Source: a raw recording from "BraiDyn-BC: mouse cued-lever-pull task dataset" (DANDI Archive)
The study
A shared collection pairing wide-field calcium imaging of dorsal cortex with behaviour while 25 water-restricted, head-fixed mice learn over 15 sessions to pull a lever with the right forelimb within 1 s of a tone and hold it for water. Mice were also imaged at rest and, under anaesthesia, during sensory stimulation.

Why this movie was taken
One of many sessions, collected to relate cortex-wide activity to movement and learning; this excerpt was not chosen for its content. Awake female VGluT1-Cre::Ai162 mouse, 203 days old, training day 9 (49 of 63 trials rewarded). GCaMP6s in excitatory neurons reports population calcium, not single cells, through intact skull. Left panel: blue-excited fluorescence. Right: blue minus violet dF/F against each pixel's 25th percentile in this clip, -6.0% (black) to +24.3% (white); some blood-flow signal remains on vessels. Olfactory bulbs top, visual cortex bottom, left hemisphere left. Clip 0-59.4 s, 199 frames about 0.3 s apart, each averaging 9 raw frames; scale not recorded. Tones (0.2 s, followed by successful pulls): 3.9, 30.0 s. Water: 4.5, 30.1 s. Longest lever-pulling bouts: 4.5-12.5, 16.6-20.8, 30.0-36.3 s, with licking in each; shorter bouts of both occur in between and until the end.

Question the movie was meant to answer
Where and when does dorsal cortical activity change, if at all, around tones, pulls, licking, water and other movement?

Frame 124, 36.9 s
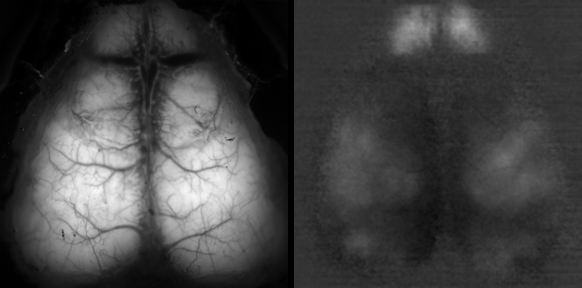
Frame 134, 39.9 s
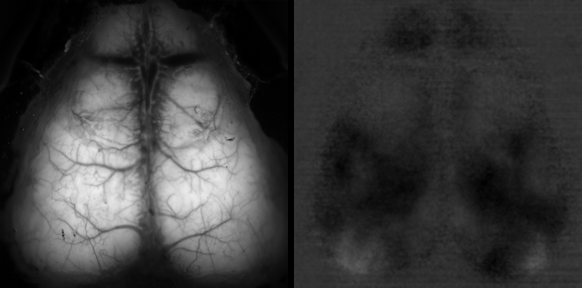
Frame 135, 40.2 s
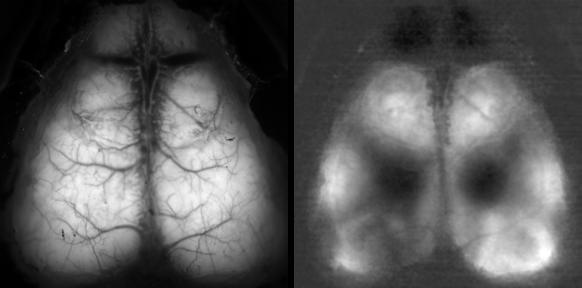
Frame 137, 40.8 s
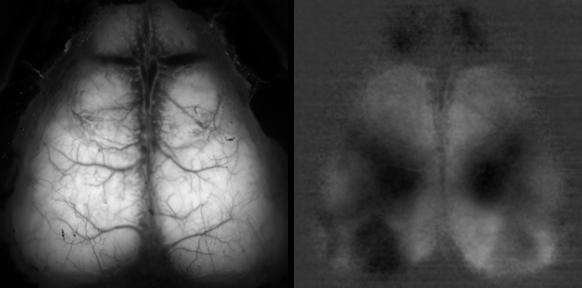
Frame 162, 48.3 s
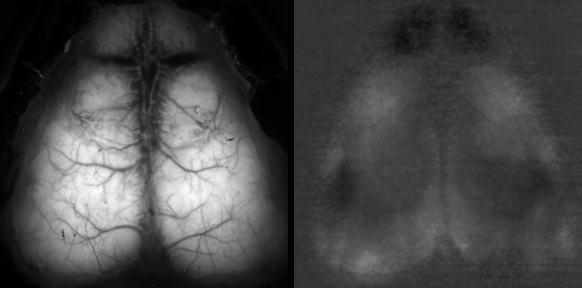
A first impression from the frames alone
Brief cortex-wide event outside recorded pulls and licks forms the near-inverse of the movement map. Within one 0.3 s frame at 40.2 s, medial frontal and lateral cortex reach about 15% and right visual cortex about 17%, while the paired central limb and trunk territories stay dark. Movement bursts usually light those territories. There is no tone, water, pull, lick or midline vessel flash, and the event largely ends by 40.8 s. Licking starts at 41.0 s and a pull at 41.1 s. It could be a premovement or arousal state, a whisk, eye or facial movement, or a spontaneous synchronous event. Abnormal brief synchronous events are known in some GCaMP6 transgenic lines, so that should be excluded, although this one is no larger than the movement bursts.

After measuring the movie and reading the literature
Abrupt cortex-wide flash recurs in one mouse
In one mouse, large parts of both cortical hemispheres lit up within a third of a second and faded in under a second, with no lever pull or lick recorded; unusually sharp flashes, though with different maps, recur in this mouse's two other movies and could be either abnormal "interictal-like" bursts or normal brain-state bursts, which these data cannot tell apart.

At 40.2 s this mouse's cortex switches on within one 0.3 s frame. Medial frontal cortex, both lateral margins, retrosplenial and right visual cortex rise from near or below baseline to 10-19%, while the paired limb/trunk patches and olfactory bulbs stay dark. Most of it is gone two frames later. No other change in the minute is as abrupt. The blue channel alone gives the same map and there is no image shift or repeated frame, so it is very probably neural.

The first reader's wording needs trimming. The map is only weakly anticorrelated with the lick/pull map (-0.18, reaching -0.50 two frames later): a different pattern, not an inverse. Its mean size is ordinary, as the reader said; its speed is not.

Speed matters because abnormal events in GCaMP6 lines are recognised by being tall for their width. By that measure this mouse has 14 sharp events in 3 of 3 one-minute movies: one here, four on day 14, nine at rest before training. Two other awake mice have one between them and an anaesthetised mouse none; the count barely moves with block size or threshold. The resting rate, 0.15 Hz, and the size match published interictal-like events, and none of the nine is within 0.45 s of a recorded pull or lick onset.

Several results go the other way. Three of four day-14 events fall at bout onset, more than shifting predicts (p = 0.03). The maps are not stereotyped (median correlation 0.03 and 0.25) and often favour visual and retrosplenial cortex, unlike the mostly antero-lateral published events. With an absolute threshold one of the other mice also shows a few. A faint form of the 40.2 s map also tends to appear just before bouts.

The tests that would decide, local field potential, face and eye video and raw 30 Hz frames, could not be run. I put interictal-like at about 45% and a normal arousal or premovement burst at about 43%: effectively a tie.

The source paper says its animals showed no aberrant short, large events, with a figure I could not see. The nearest paper I opened does not include this reporter, and the paper describing the reporter could not be opened. What is left as new is one mouse with the calcium signature of a known kind of event.

Practical step: run the prominence-width test at 30 Hz on all 25 mice, against face video, before using this mouse's resting recordings for connectivity.

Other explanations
1. Normal arousal, premovement or state-transition burst, including an unrecorded whisk, eye, face or startle movement (about 43%). For: 3 of 4 day-14 events at bout onset; map varies as normal activity would; a weak form of the 40.2 s pattern rises 0.9-0.3 s before bouts in this clip even without this event (mean correlation 0.13 versus -0.11 for circular shifts, 0 of 190 shifts as high; a post hoc test). Against: that weak form projects at most 1.8 versus 5.8 at frame 135, it is absent or negative before several bouts (16.6, 22.0, 37.7, 45.0 s), and 0 of 9 resting events coincide with a pull or lick onset. Face video is needed; the load value is a 2 s mean.
2. Sleep-like slow wave or up-state after a quiet trough (about 10%). For: cortex is below baseline for about 0.9 s before; events commoner at rest. Against: the mouse was licking and pulling around it on day 9; no sharp class under anaesthesia, though that is a different mouse. No arousal measure was available.
3. Blood flow, motion, illumination or frame artefact (about 2%): blue-only map agrees, no shift, area-specific edges, no repeated frame.

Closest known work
PMC5604087 (Steinmetz 2017; opened), nearest. Same: brief, large, wide, mostly bilateral events detached in prominence versus width, no obvious behaviour; seen in 1 of 5 Slc17a7-Cre;Camk2a-tTA;Ai93 mice and in 1 of 4 mice of a GCaMP6s line (Ai94). Differs: Ai162 is not in its tables; its events are mostly antero-lateral, stereotyped within an LFP recording, and confirmed by LFP; here maps vary and there is no LFP. What is left as new: the same kind of calcium signature in one VGluT1-Cre::Ai162 mouse.
PMC12307678 (source; opened in passages): same line and data, reports such events absent.
PMC5550430 (Rossi 2017; opened in passages): drug-induced focal interictal events in awake visual cortex, synchronous at homotopic sites.
PMC9671502 (opened in passages): widefield activity structured seconds before self-initiated lever pulls; supports rival 1.
PMC6510533 (abstract only): normal bilateral spontaneous fluctuations, weakest in monocular V1.
PMC6086366 (Daigle 2018; cited by the source alongside Steinmetz; could not be opened), so Ai162 may already be covered there.

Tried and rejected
- Exact-map search after registering the other movies: best match in the same mouse 0.73, but at low amplitude (spatial SD 2.2%); at matching strength (frame 79, day 14) 0.51; best in other mice 0.41-0.52. The exact map does not recur.
- Fixed cut (15% prominence, under 1 s): also picks 6 events in rec_16131122, which lie on that movie's continuous cloud (maximum slope 2.7 times median). An absolute 25%/s slope cut picks 3 there.
- 'Inverse movement map': correlations too weak.
- Averaging: 9 raw frames per displayed frame blunt and widen events; they cannot invent a flash, but they hide onset order and true duration, and could merge two brief events. The baseline is a fixed per-pixel percentile and cannot create a one-frame jump. Amplitudes depend on the clip chosen, so events were compared with each movie's own median. One-minute excerpts make all rates rough.
- Violet alone was only approximated as blue minus corrected; unreliable in dim pixels.

